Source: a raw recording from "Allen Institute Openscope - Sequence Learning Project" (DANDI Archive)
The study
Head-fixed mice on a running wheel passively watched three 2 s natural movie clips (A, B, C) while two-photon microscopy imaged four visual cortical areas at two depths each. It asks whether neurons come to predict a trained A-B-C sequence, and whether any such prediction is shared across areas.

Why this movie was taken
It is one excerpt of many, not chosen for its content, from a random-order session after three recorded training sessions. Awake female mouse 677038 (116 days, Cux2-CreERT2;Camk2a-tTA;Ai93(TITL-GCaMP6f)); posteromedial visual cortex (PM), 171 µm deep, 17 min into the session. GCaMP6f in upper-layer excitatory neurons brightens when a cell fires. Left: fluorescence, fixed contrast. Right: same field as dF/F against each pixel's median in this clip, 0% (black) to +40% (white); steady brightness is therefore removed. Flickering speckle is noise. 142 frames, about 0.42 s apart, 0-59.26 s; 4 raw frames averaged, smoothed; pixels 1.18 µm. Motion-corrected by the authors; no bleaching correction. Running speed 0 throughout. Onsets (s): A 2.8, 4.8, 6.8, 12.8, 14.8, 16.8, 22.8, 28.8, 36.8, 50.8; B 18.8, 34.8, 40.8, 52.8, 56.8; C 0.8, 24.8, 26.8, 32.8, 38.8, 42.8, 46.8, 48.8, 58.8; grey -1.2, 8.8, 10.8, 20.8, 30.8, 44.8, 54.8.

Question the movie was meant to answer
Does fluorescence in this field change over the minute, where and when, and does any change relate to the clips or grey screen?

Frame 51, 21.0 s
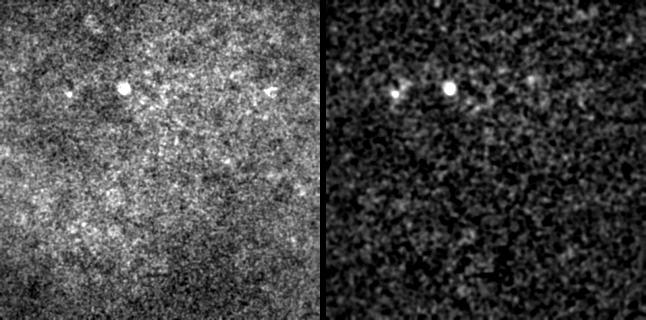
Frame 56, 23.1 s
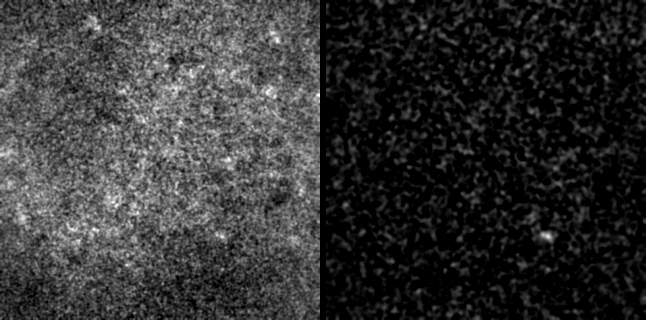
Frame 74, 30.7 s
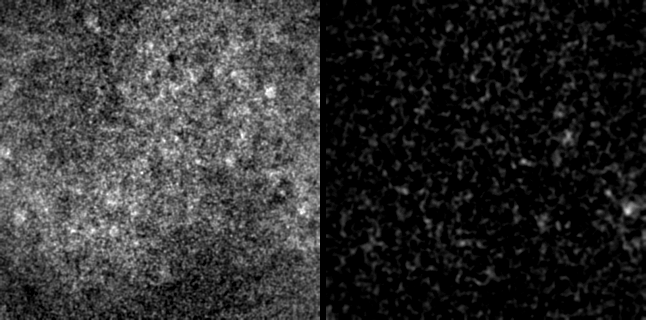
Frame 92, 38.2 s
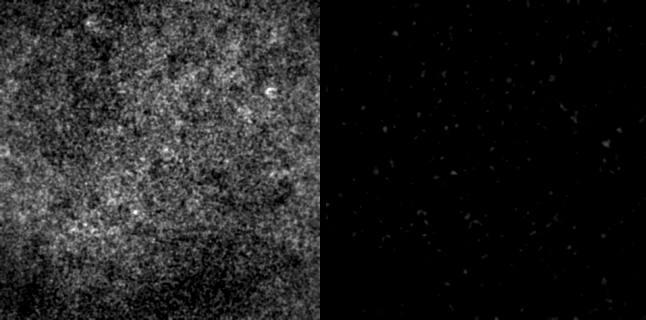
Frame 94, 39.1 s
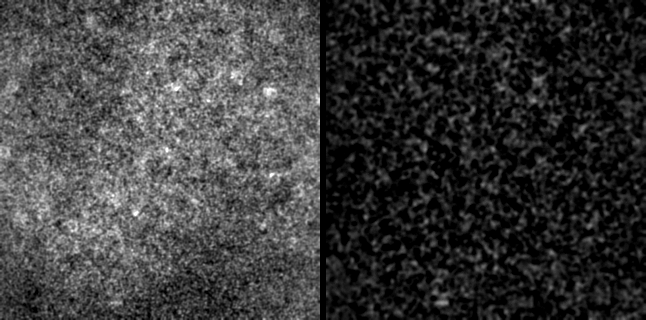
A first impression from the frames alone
One structure repeatedly fires within about 0.1-0.3 s of the end of clip B. It brightens at 21.0, 37.0, 42.9 and 55.1 s and not clearly elsewhere, which is unusually regular for sparse layer 2/3 activity. The frames cannot separate a response to the last images of B (plus visual latency) from an offset response. It is smaller than most active somata here and had a fainter patch beside it at 21.0 s, so it may be a dendrite or a soma clipped by the plane.

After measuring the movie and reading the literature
A tiny spot fires as clip B ends
One small spot in one mouse's higher visual cortex lit up around the end of movie clip B on 9 of 11 showings, in two one-minute excerpts recorded a week apart, and at 0 of 49 ends of the other clips or grey screen; whether B's last images or B's disappearance drives it is not settled.

Tests that are missing come first. Nothing here can say what drives this response: that needs clip B cut short, frozen or reversed. Whole-session trials, raw frame rate and adjacent planes were not available either.

What is seen is firm but small: one structure in one mouse. A spot about 8 µm wide, less than half the width of a neighbouring active soma, brightened by 17-32% in four frames of the minute, each the first labelled after a clip B ended; no other frame exceeds 2.1 SD. The fifth B gave nothing. Because the spot was picked after the fact, I searched every patch against clips A, B and C and eight lags with shuffled clip labels; it passes modestly (p between 0.01 and 0.05).

Replication is what carries the claim. The same field seven days earlier registers well. At the mapped point the signal rises at 5 of 6 B ends and none of 24 others, and none of 20,000 shuffles does as well. Together: 9 of 11 B ends, 0 of 49 other ends. Image shift, focus and brightness are ordinary at the event frames in both movies. Four-frame averaging blurs timing to about 0.4 s but could not create this.

The first reader said that the frames cannot separate B's last images from its disappearance. That is right. An offset response common to all stimuli is excluded. One earlier trial shows clear signal in a frame that began before offset, under every setting tried, but the other eight depend on whether a label marks the first raw frame or the bin centre, and on the assumed decay. I lean only slightly to the last images (55%).

A learned expectation of C remains possible but weak: the two B trials followed by C were the two weakest of five (rank p = 0.1), and the earlier session has no B-C pair. In the first training session nearby structures already fire late in B, but the mapped pixel itself does not (0 of 10), and I could not match identities.

Stability is not general here: three other clip-locked spots did not clearly repeat a week earlier, and one of them fires late in A, so end-of-clip firing is not special to B.

The nearest paper opened, PMC8397750, describes sparse episodes at fixed movie times that persist over weeks in V1; PMC10619982 reports brief movie fields in AM-PM. No paper on this dataset was found. What is left is a replicated single instance of a known kind.

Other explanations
1. B-specific offset or transition response, about 37%. For: with first-raw-frame labels most trials fit a start at or after 2.05 s, and it occurs whatever follows. Against: the early trial at 34.8 s. An offset response common to all stimuli is excluded: 0 of 49 ends of A, C or grey.
2. Learned expectation or omission signal for C, about 5%. For: trained on A-B-C before both random sessions; in the main movie the two B trials followed by C are the two weakest of five (17% and about 1%, against 22-32%; rank p = 0.1). Against: two trials only; rec_16014689 has no B-C pair and one B-grey trial there was also weak (about 8%); late-B firing occurs about 15 px from the mapped position in the first training session, repeats 4-14 of 500, though in structures not shown to be the same.
3. Chance alignment after searching, below 1%.
4. Motion, focus, flicker or light leak, below 1%: event frames have ordinary shift, focus and brightness in both movies, and the signal is local, positive and clip-specific.

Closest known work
Nearest, PMC8397750 (opened, passages read): in mouse V1 layer 2/3, natural-movie responses are sparse episodes, precise in time across weeks but unstable in gain. Same: a brief episode at a fixed movie time, kept over a week. Differs: PM, GCaMP6f, 2 s clips in random order, one small structure, at the clip's end. What is left as new is only this instance, n = 1 structure.
PMC10619982 (opened, passages read): 97% of LGN, V1 and AM-PM units are movie-tuned, with fields from 0.02 to 20 s. Same: a brief movie response in PM. Differs: Neuropixels, one 30 s movie; no clip boundary or tracking of a unit over days in the passages read.
PMC10849505 (opened, passages read): V1 layer 2/3 after sequence training shows raised activity at an omitted element but no substitution error. Relevant to rival 2; static images in V1.
Not opened, abstracts only: PMC8397766 (drift of V1 movie responses over weeks); PMC10192216 (somata and apical dendrites over days).

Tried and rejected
Rejected: chance; motion, focus and brightness; an offset response common to all stimuli (0 of 49).
Tried, inconclusive: sub-frame latency to separate last images from offset; the answer depends on the label convention and the assumed decay. My first submission leaned on it at 70%; I have lowered that to 55%.
Tried, no claim: a parent cell. In rec_16014641 a soma at (95,97) and a small spot at (75,96) both fire late in B (correlation 0.55), the spot about 4 px from its mapped position, but the local match is weaker (r = 0.61) and firing is about 0.3 s earlier. The directly mapped pixel (80,94) has 0 of 10 B ends above 4 SD, and the soma's mapped site is silent at the events in both later movies.
Against generality: the other clip-locked spots of the main movie, (216,105), (222,237) and (288,108), did not clearly repeat in rec_16014689. The spot at (216,105) fires late in A, 4 of 10 ends, so firing at a clip's end is not unique to B.
rec_16015670 has many clip-locked patches, mostly to A.
Processing: averaging four raw frames limits timing to about 0.4 s and shapes the one-frame look of the events, but cannot create clip-specific events at one place in two recordings. This is a single plane, so a neurite and a clipped soma look alike. The excerpts are one minute, with 5 and 6 B ends, and were not chosen for content.
Not testable here: raw frame rate, adjacent planes, whole-session trials, altered B clips.

